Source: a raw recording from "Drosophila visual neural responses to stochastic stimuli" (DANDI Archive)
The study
The authors alter ion channel expression in single cell types of the fly motion-detection circuit and ask how the timing of excitatory and inhibitory inputs sets the speed tuning of the direction-selective cells T4 (light edges) and T5 (dark edges). T4 receives excitation from Mi1 and Tm3 and inhibition from Mi4 and CT1.

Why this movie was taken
It is one of many recordings across genotypes and controls, not chosen for what it shows, and may be uneventful. Living female fly overexpressing the potassium channel slowpoke in Mi1; two-photon imaging (930 nm) of T4 and T5 in the optic lobe with GCaMP6f, brighter as calcium rises. Left: fluorescence, fixed contrast. Right: dF/F against each pixel's 25th percentile in this clip, -38.7% (black) to +437.9% (white), dim pixels damped. The session included sine-wave gratings, but stimuli and their times in this clip are not stored. Clip 0 to 59.69 s, 195 frames, each averaging 4 raw frames (1-780 of 12762) at a stated 13 Hz (series header says 3 Hz, taken as an error). 1 px smoothing; scale not recorded. Frames appear already motion-corrected, which can leave black margins and jumps; stripes or uniform flicker are probably stray stimulus light. The view may be rotated or mirrored.

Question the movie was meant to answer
Does calcium in T4 and T5 neurons change during the session in a fly with altered Mi1, and if so where and when?

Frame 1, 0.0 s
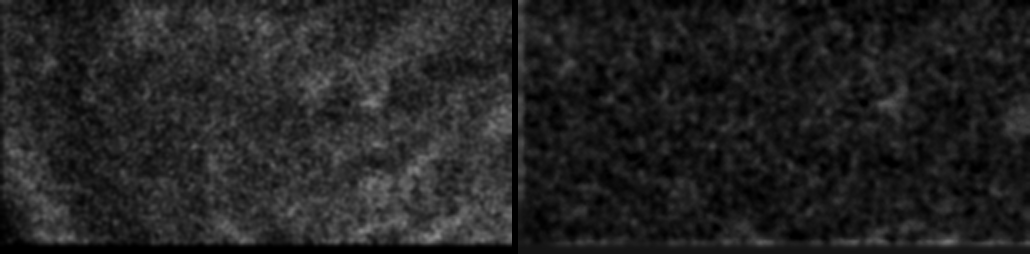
T4 and T5 cells are near their resting calcium here: GCaMP6f is dim and grainy, and dF/F is close to baseline almost everywhere. The labelled neurites form faint oblique bands with darker gaps between them, probably the layered terminals of the lobula plate, though this view alone cannot confirm the neuropil. One small patch in the bands stands slightly above its own baseline, which could be weak local activity or photon noise; a single frame cannot separate them.

Each T4 cell compares light signals from neighbouring points in visual space. From other work, Mi1 and Tm3 excite its dendrite in the medulla, while Mi4 and CT1 inhibit it from offset positions, so an edge moving the preferred way depolarises the cell and calcium enters. T5 does the same for dark edges in the lobula, with different inputs. Their axons sort by preferred direction into four lobula plate layers.

Slowpoke is a calcium- and voltage-activated potassium channel. Extra copies in Mi1 should alter how fast Mi1 repolarises, and so when excitation reaches T4 relative to inhibition, possibly shifting its speed tuning. T5 lacks direct Mi1 input and should be less affected. What follows will show whether groups of terminals leave this resting state together.

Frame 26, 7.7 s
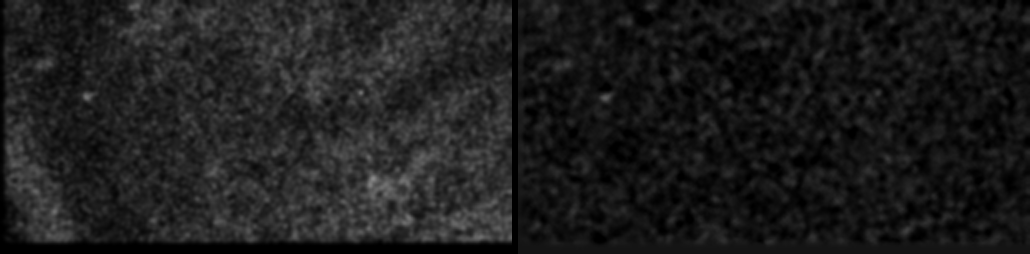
The T4 and T5 population stays near resting calcium over these 7.7 s. GCaMP6f in the banded neurites remains dim, and no layer or group of terminals brightens together as a drifting grating would be expected to make them do. The field as a whole dims by about a tenth without any local pattern, which suggests slightly less stray light rather than a fall in calcium. Either no effective motion reached these cells, or their responses are too small to see here; this does not tell us what extra slowpoke in Mi1 does.

Two small sites stand out. The patch noted at the start fades, brightens again at about 3.7 s and is gone now, so its return favours a real structure over photon noise. A punctum in the darker gap beside the far band is visible at 3.7, 6.5 and 7.7 s, but its brightness jumps between neighbouring frames. It could be a single varicosity with fluctuating calcium; photon noise on a very small spot, or a slight remaining shift of the brain, fits equally well. The brief bright strip along the lower border comes from such shifts, not from calcium.

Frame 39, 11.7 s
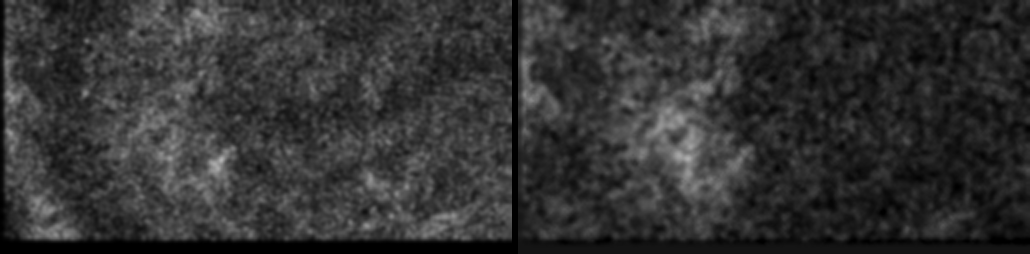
T4 and T5 neurites now leave rest in groups, probably because a bright stimulus has started to move on the screen. From about 8.9 s the whole field brightens by a similar amount in dim and bright tissue, as stray screen light would, rather than calcium. On top of this, GCaMP6f rises weakly at 9.8 s along the edge of the band beside the oblique gap; by 10.5 s this edge, the far band and patches between them are brighter, and most of these local rises fade by 11.1 s.

An ordered rise then begins beside the far band. A short streak at the gap punctum's place at 11.1 s becomes a curved arc along the inner margin of that gap at 11.4 s. By 11.7 s a broad territory just beyond the arc is active, while the opposite half shows only the added light. Neighbouring terminals depolarising in turn, as motion crosses the retinotopic map, would do this. The quiet half keeps its position and texture, so a focus shift is not needed.

Other flies of this dataset, genetic controls included, become active at nearly the same time, which points to a shared stimulus and not to slowpoke in Mi1.

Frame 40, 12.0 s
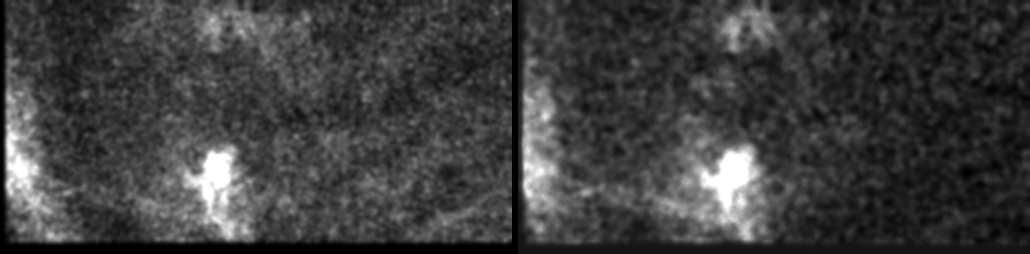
The calcium front in the T4/T5 terminals reaches the leading edge of the territory active at 11.7 s and grows much stronger. Within one frame (0.31 s) a compact, branched group, with a stalk and a side lobe, goes from a faint spot at that edge to the top of the dF/F range, while the broad territory behind it fades as calcium is cleared. The far band and a patch across the oblique gap, at the opposite border, brighten too, so more than one layer or part of the map responds at once. Thin strands also light up between the far band and the stalk, probably fine processes that were too dim to see at rest.

Resting GCaMP6f is so dim that newly active neurites can appear from nothing, so a change of outline does not require new tissue in focus. Tissue not yet recruited keeps its place to within half a percent of the view's width and keeps its texture, and the oblique gap is still there, though less distinct. A brain movement should have changed that half as well, so fast calcium entry is the better reading. The screen light still adds a little to dF/F everywhere.

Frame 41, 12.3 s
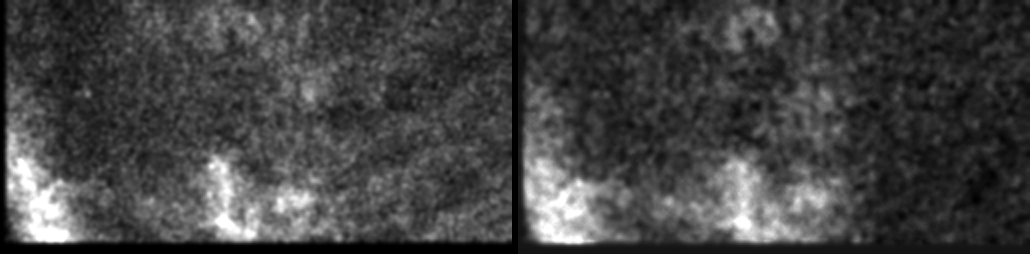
Calcium activity moves on to the next group of T4/T5 terminals while the group behind it decays. In 0.31 s the compact structure loses its broad head and side lobe, leaving a dimmer stalk with a bright spot at its base, and a separate lobed patch lights up beside it, farther from the far band. The far band itself reaches its highest signal now, spreading inward at its lower end and fading higher up. Across the oblique gap a faint new spot appears, also farther along in the same direction, so two rows of terminals may be recruited side by side.

A loss over a few tenths of a second suits calcium being cleared and GCaMP6f releasing it. Lobes can vanish while the stalk stays if their terminals were active earlier or more briefly. Tissue ahead of the front has not shifted or changed its texture, which argues against the brain sliding through focus. Motion crossing the retinotopic map remains the simplest cause, although the screen itself is not recorded.

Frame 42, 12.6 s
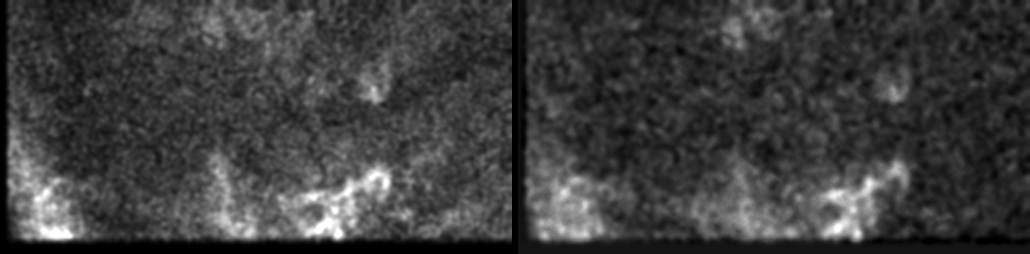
The calcium front takes another step away from the far band, recruiting a new set of T4/T5 neurites. The lobed patch beside the stalk gives way within 0.31 s to a sharper, branched group with open loops and a hooked process reaching ahead, while the stalk and far band dim where they stood. Across the oblique gap a small cup-shaped group brightens at the margin patch noted at the start of the clip, one step beyond the faint spot of 12.3 s, so a second row of terminals seems to keep pace with the first.

Activity passing between neighbouring terminals explains this better than movement of the brain: the structures left behind fade in place, and the unrecruited tissue has shifted by less than a thousandth of the view's width. An edge crossing neighbouring columns in turn would recruit them in this order.

The dark centres of the loops are probably unlabelled profiles enclosed by GCaMP-filled neurites; nuclei of labelled cell bodies, which largely exclude the sensor, are another possibility that cannot be tested without a scale.

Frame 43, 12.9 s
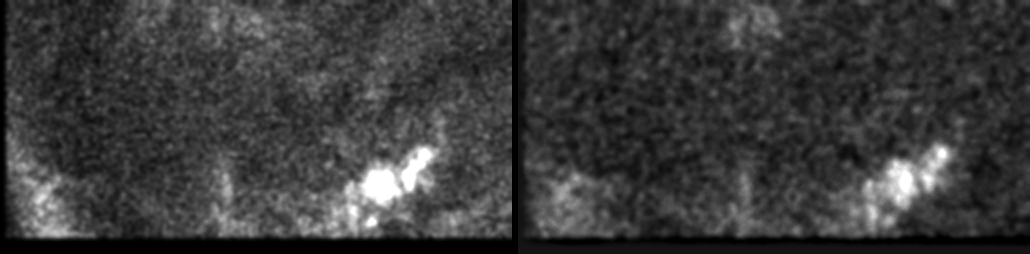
T4 and T5 terminals are activating one group after another, with calcium rising ever farther from the far band. The looped, hooked structure gives way within 0.31 s to a compact bright mass and a separate beaded strand beyond it. This continues an advance that began with the arc beside the far band at 11.4 s and passed through the stalk, its neighbouring patch and the hook. The stalk stays in place as a thin, dim process and the far band fades where it stood, as GCaMP6f would if calcium were being cleared. An edge crossing the retinotopic map would recruit neighbouring columns in this orderly way.

The small group across the oblique gap is lost at the same time, as expected if its terminals were active only briefly. An oblique sheet of neurites sliding through focus would also seem to advance, but the tissue that is not active has hardly shifted during the sweep, so this is much less likely.

The field-wide light stays high, so the screen is probably still bright. This suits an advancing light edge, and hence T4, but the movie cannot separate T4 from T5.

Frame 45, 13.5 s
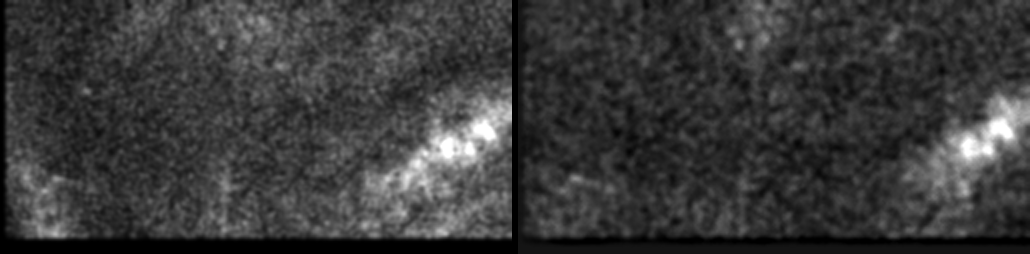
T4 and T5 terminals continue to be recruited in sequence, with the calcium front running alongside the oblique gap, a little way inside the band, to the edge of the view. At 12.9 s a beaded strand lay ahead of the bright mass. By 13.2 s the brightest GCaMP6f is roughly where that strand was, with a fainter lobe ahead, and by 13.5 s that lobe's position and the tissue beyond it are brightest. The neurites behind dim to a diffuse glow, as expected while calcium is cleared.

The front crosses about two fifths of the view's width per second at a fairly even pace, while the fading stalk and the patch at the opposite border stay put. An even pace along one strip suits an edge moving at constant speed over neighbouring columns of the retinotopic map. A sideways shift of the whole brain is ruled out by the stationary structures, and a tilted sheet passing through focus is unlikely because the quiet tissue keeps its texture.

In control flies of this dataset the same kind of front runs in the same direction at this time, so the sweep itself does not depend on extra slowpoke in Mi1.

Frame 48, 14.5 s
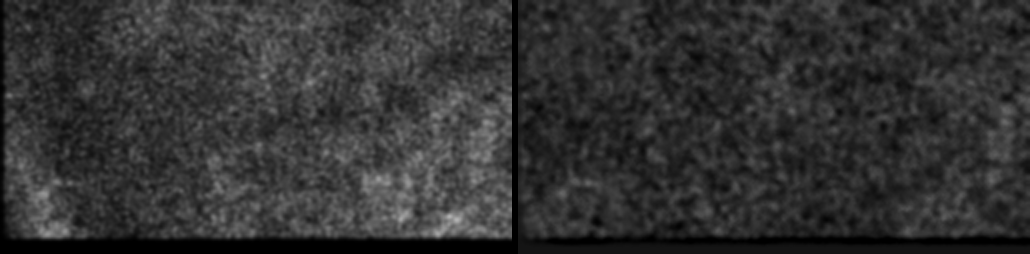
The calcium front in the T4 and T5 terminals reaches the edge of the view and leaves it, so local activity ends while the background stays raised. At 13.8 s GCaMP6f is brightest right at that edge, one more step alongside the oblique gap, while the two bright spots of 13.5 s are already dim. By 14.2 s only a diffuse glow remains, and by 14.5 s no territory stands out clearly. A loss over a few tenths of a second suits calcium being pumped out and GCaMP6f releasing it. The front may continue in terminals out of view.

The cells have not simply returned to the starting state in dF/F: the whole field sits about 40% above its baseline. Dim and bright tissue gained nearly the same amount of light, which is what a screen left bright would add, so this plateau is mostly stray light and not calcium. A small diffuse calcium rise beneath it cannot be excluded.

From the arc at 11.4 s the sweep took about 2.5 s. With the light rising just before and during it, a bright edge crossing the screen, driving T4, is the likely cause.

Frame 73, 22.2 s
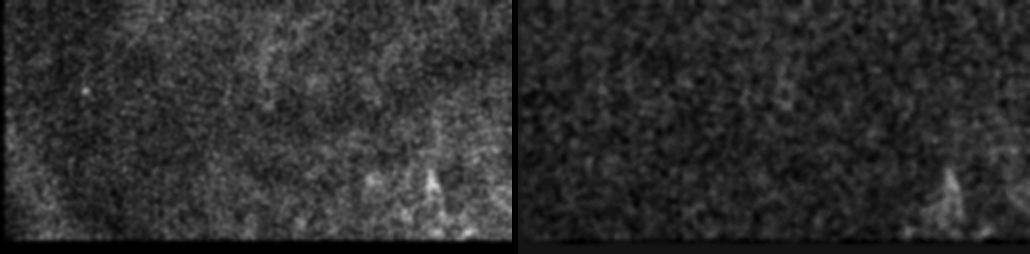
Most T4 and T5 terminals stay locally quiet for another 6 s or so, under a screen that is probably still bright, and then one small group becomes active as the light begins to fall. The field holds at about 40% above its dF/F baseline until about 20.3 s and then declines smoothly, as stray stimulus light would. Tissue across the oblique gap stays a little brighter than this added light explains, perhaps a weak sustained response in some terminals. From 16.9 to 18.5 s a patch at the margin of the oblique gap and a fine process nearby rise weakly, then largely fade by 20.9 s.

From about 21.5 s a tapered process brightens in the band below the oblique gap, opposite the far band, and it is clear by 22.2 s. The oblique gap and dim bands keep their places, so local calcium entry into a terminal or neurite bundle is the simplest reading. Its start soon after the light begins to drop could mean that it prefers darkening, as T5 does, but one site cannot show this. No ordered advance is visible in this interval.

The gap punctum is clear at 22.2 s where it stood before, so it is a persistent structure.

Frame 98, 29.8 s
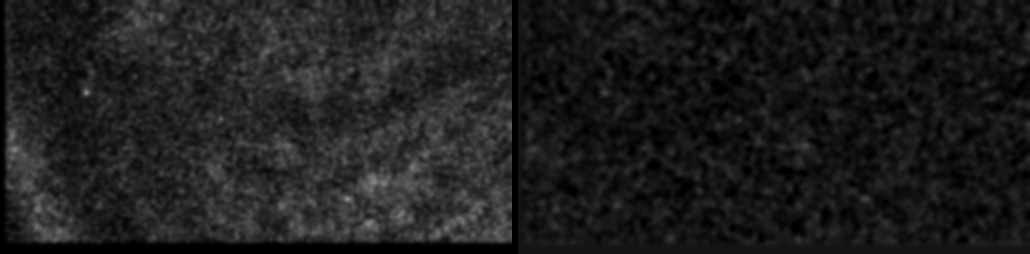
T4 and T5 terminals go through a second ordered sweep, this time while the screen light is falling, and then return to rest. At 23.7 s a patch brightens beside the far band, and by 24.0 s a broader territory just beyond it does. The front is a branched cluster near the lower border at 24.3 to 24.6 s, then moves into the band below the oblique gap at 24.9 to 25.2 s and ends in a compact spot farther along at 25.5 to 25.8 s. Each group dims as the next brightens, as when calcium is cleared behind an advancing drive. The direction and strip match the first sweep, away from the far band, and a row across the oblique gap brightens briefly alongside it.

The field light declines from about 20.5 to 29 s, so a dark edge replacing the bright screen is the likely stimulus and T5 the likely responder. From other work, T4 and T5 with the same preferred direction end in the same lobula plate layer (PMC5582866), which would put both sweeps in one strip.

The far band stays modestly raised until about 28 s, apart from a registration edge at its border, and dF/F is near baseline at 28.6 and 29.8 s. Control flies show the same sweep at this time.

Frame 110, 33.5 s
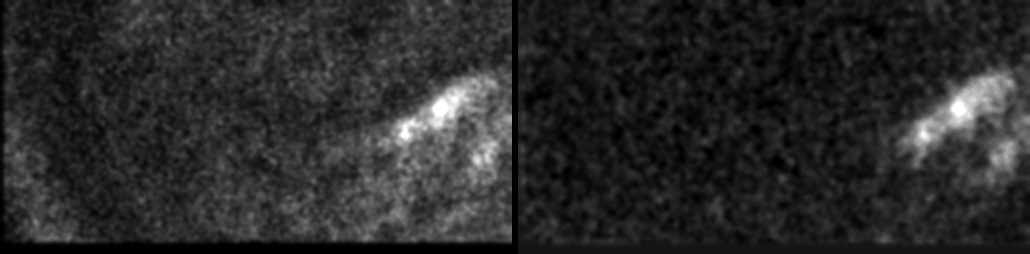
T4 and T5 neurites begin a new local activation after about 4 s near rest, with calcium rising strongly in one territory and spreading inward from the edge of the view. GCaMP6f stays near baseline through 32.6 s. At 32.9 s a faint rise appears where the oblique gap meets the edge, by 33.2 s a bright arc fills that corner, and by 33.5 s an elongated, branched group along the gap's border is bright, with its peak a clear step farther in. Its two brightest spots may be swollen terminals or overlapping processes. A separate, weaker patch, part of the 33.2 s arc, stays lit deeper in the band.

Three successive steps give a direction, opposite to both earlier sweeps, as motion the other way across the retinotopic map would produce. The far band and most other tissue barely change, so this is neither stray light nor a uniform calcium rise, and the quiet tissue has not moved, so a focus shift is unlikely.

The field-wide light is just starting to climb again, which suits another bright edge and hence T4. Control flies are recruited from the same side at nearly the same time.

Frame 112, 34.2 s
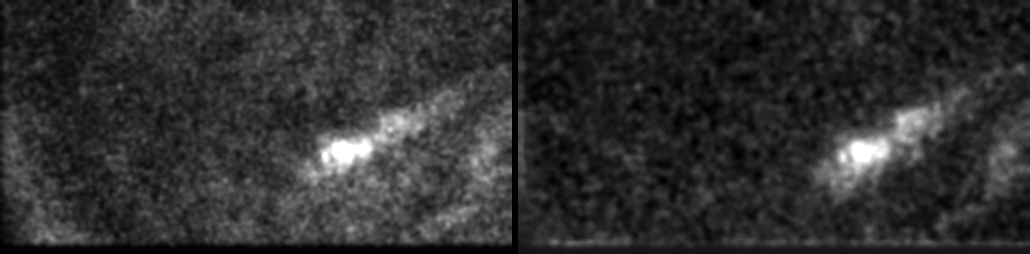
Calcium activity travels on through the T4 and T5 neurites along the border of the oblique gap, from the edge of the view into the tissue. The weaker leading spot at 33.5 s lies about where GCaMP6f is brightest at 33.8 s, and the leading tip of 33.8 s lies about where it is brightest at 34.2 s, with a fainter glow already ahead. Behind the front, neurites dim over a few tenths of a second, as expected while calcium is cleared.

This relay suits neighbouring terminals being recruited in turn, as motion across the retinotopic map would do. The front runs nearer the oblique gap than the two earlier sweeps, which went the other way through a parallel strip deeper in the band. Neighbouring lobula plate layers with opposite preferred directions would give exactly this arrangement; from other work, layer 1 prefers front-to-back and layer 2 back-to-front motion (PMC5582866), though which strip is which cannot be told here.

The deeper patch and the quiet tissue stay in place while the front advances, arguing against brain movement. The field light keeps rising, as if a bright edge were filling the screen.

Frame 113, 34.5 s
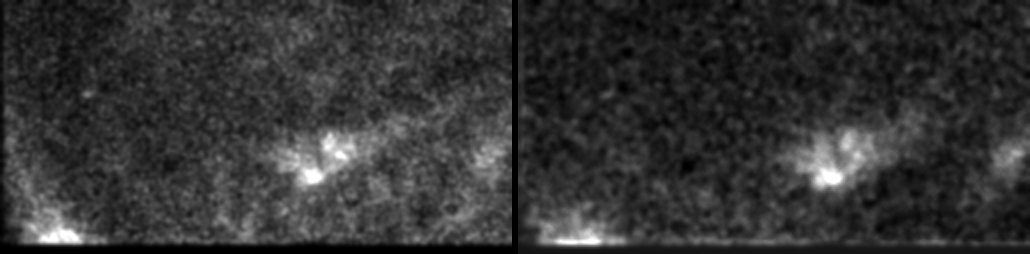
The calcium front in the T4 and T5 neurites takes another step away from the view's edge, nearly as bright as before but smaller and divided. GCaMP6f is brightest about where the faint leading glow lay at 34.2 s. The earlier peak has dropped to smaller spots, and the strand behind it has nearly faded, as expected if calcium is cleared after each group is recruited. The V-shaped outline could be two neighbouring terminals or branches around an unlabelled profile.

A separate group at the lower end of the far band brightens within the same 0.31 s, too far ahead for the front to have reached it by the same steps. The far band also lit up during the first sweep, when the light was rising, so it is probably another layer or set of columns responding to the same bright stimulus. The flat strip along the border is probably a registration edge, but the signal extends inward beyond it, so a calcium rise is likely.

The deeper patch and the gap punctum hold their places, so the brain has not moved appreciably.

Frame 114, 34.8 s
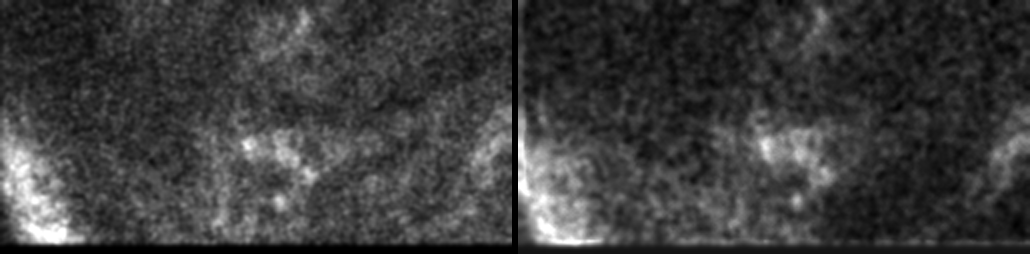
The strongest calcium signal in the T4 and T5 neurites moves from the travelling front to the far band. The group at the band's end spreads within 0.31 s into a broad, very bright territory along the band. It is raised in both raw GCaMP6f and dF/F and reaches well into the tissue, so a registration edge cannot explain all of it, though the narrow rim at the view's border may be inflated. Nearly the same part of the far band became almost as bright at 12.3 s, so this is tissue that responds repeatedly rather than new tissue entering view.

The original front weakens: its old peak is now a faint spot, and the brightest one lies a step ahead, within a loose arc of small spots. Calcium clearance behind and more scattered recruitment ahead would produce this.

A faint patch also appears across the oblique gap, where another row of terminals lies, and the deeper patch stretches into an oblique strip. The gap punctum is hard to see for this frame, but the surrounding tissue has not shifted, so a change of focus is not needed. The field light is rising steeply, consistent with a bright edge still crossing the screen.

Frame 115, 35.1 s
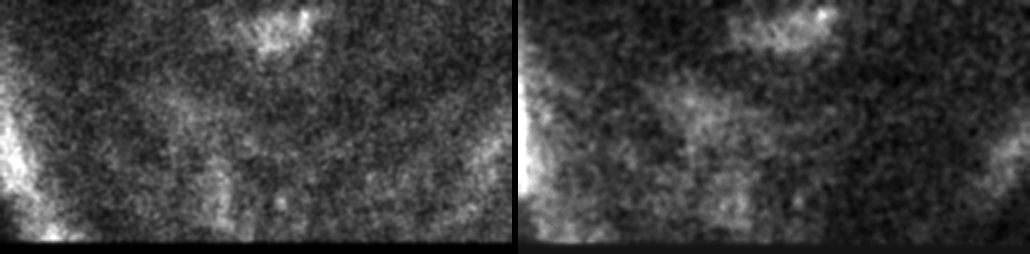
Calcium activity in the T4 and T5 neurites is now spread over several territories, and the strongest new rise lies across the oblique gap. The faint patch there at 34.8 s becomes a bright, compact group with a brighter tip, in both raw GCaMP6f and dF/F, brightening where it already lay, as local calcium entry would.

The travelling front largely dissolves. Its arc dims almost to background within 0.31 s, leaving one small spot in place, while a broad, weak glow appears ahead in the same direction. This fits clearance behind and weaker, more scattered recruitment ahead. The far band also dims and narrows, with its brightest part moving along the band toward the view's border.

The oblique strip and the small spot hold their positions, so a sideways shift of the brain is unlikely. The whole field is by now almost 50% above its dF/F baseline. Much of that is added screen light, shared by quiet tissue, so only the territories that stand out from it can be read as calcium. A bright screen nearly filled by the moving edge would leave both the high background and the last columns to respond.

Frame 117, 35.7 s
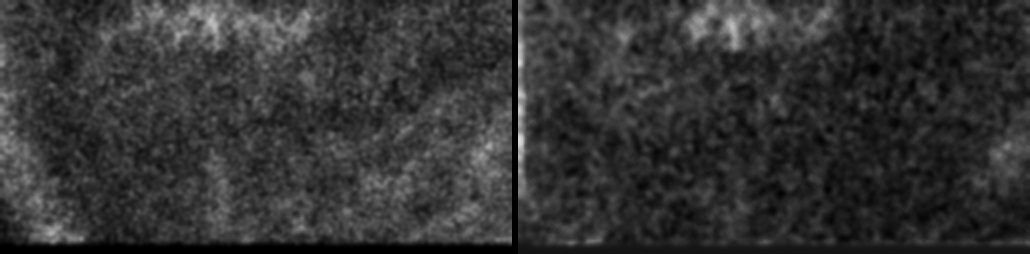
The strong local activity in the T4 and T5 population is ending, except in the group across the oblique gap, where calcium moves on toward the far band. At 35.4 s two bright spots, perhaps terminals, join this group on that side while its original tip dims. By 35.7 s the spots are weaker and GCaMP6f forms a broader, ragged patch reaching further that way. Its centre has moved in the same direction as the main front, about a second behind it, while the older part dims but stays recognisable. Neighbouring terminals recruited in turn by the same motion fit better than the whole group sliding.

The broad glow ahead of the old front shrinks and shifts one more step at 35.4 s, then is essentially lost by 35.7 s, so that relay probably ends here, about 2.5 s after it began. The far band falls from very bright to little above its surroundings over about 0.6 s, consistent with calcium clearance; the narrow rim still high in dF/F is probably a registration edge. The oblique strip fades in place, and the small spot is lost by 35.4 s.

The field as a whole stays well above baseline, as the stray light of a bright screen would keep it, so this is not yet a full return to rest.

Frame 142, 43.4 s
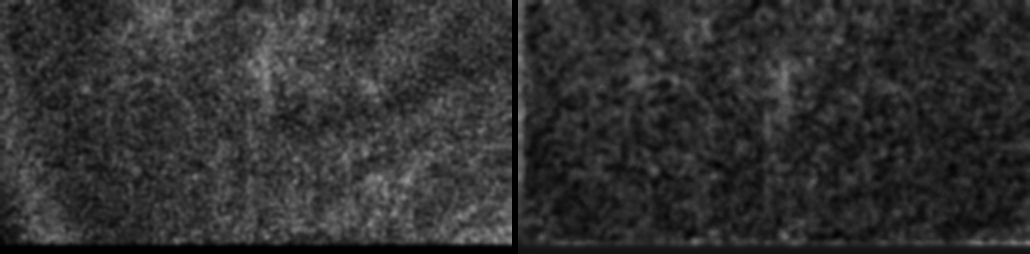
Most T4 and T5 terminals fall quiet after the sweep, but the field does not return to its dark resting level: it stays about 35% above baseline throughout. Dim and bright tissue are raised by nearly the same amount, so this is mostly stray light from a screen that has stayed bright. GCaMP6f in the group across the oblique gap dims in place by 38.2 s but remains somewhat above this added light, perhaps a weak sustained response. The deeper patch at the view's edge, lit since the sweep began at 33.2 s, lengthens along that edge and is gone by about 38.5 s. Its slow decay, over several seconds, suggests continued drive rather than the quick clearance seen behind the front.

One small site between the quiet territories then brightens from about 38.8 s. It waxes and wanes in the same place, nearly lost at 42.2 s, strongest at 42.5 to 42.8 s, and a narrow streak again at 43.4 s. Its persistence suggests a real neurite with fluctuating calcium during the bright period, though its changing outline could also reflect a thin process near the edge of focus. No ordered spread develops.

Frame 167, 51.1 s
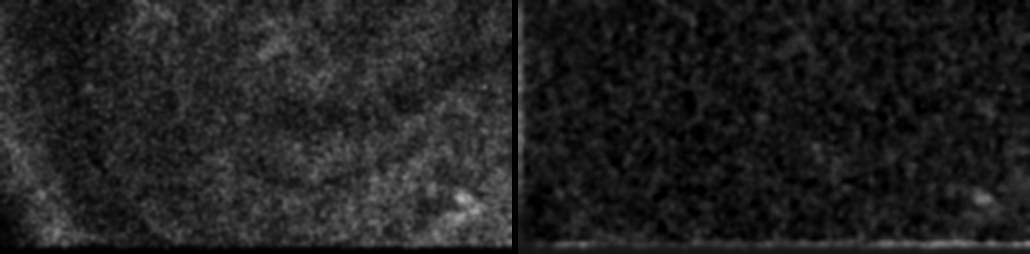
T4 and T5 neurites go through a fourth ordered sweep, running inward from the view's edge as the screen light falls, before most return to rest. At 45.5 s an arc and a small spot brighten at the edge opposite the far band. By 46.5 s the front is an elongated group along the border of the oblique gap, and by 46.8 s it is a step farther in. At 47.1 s it spreads into a broad territory, with a bright spot across the gap, and at 47.4 s a compact group and a beaded process across the gap are brightest, nearly fading by 48.6 s. Groups dim behind as others brighten ahead, as motion crossing the retinotopic map would make them do.

The front follows the gap-border strip of the 33 s sweep, in the same direction. The falling light, from about 44.6 to 50 s, suits a dark edge and hence T5, whose terminals share a layer with T4 of the same preference (PMC5582866). Control flies sweep inward at the same time.

The beaded process includes the weak recurring site of 39 to 44 s, so that site is a real neurite. A small group near the opposite lower corner brightens from 48.3 s and is only partly dimmed by 51.1 s: slow calcium, or a structure drifting through focus.

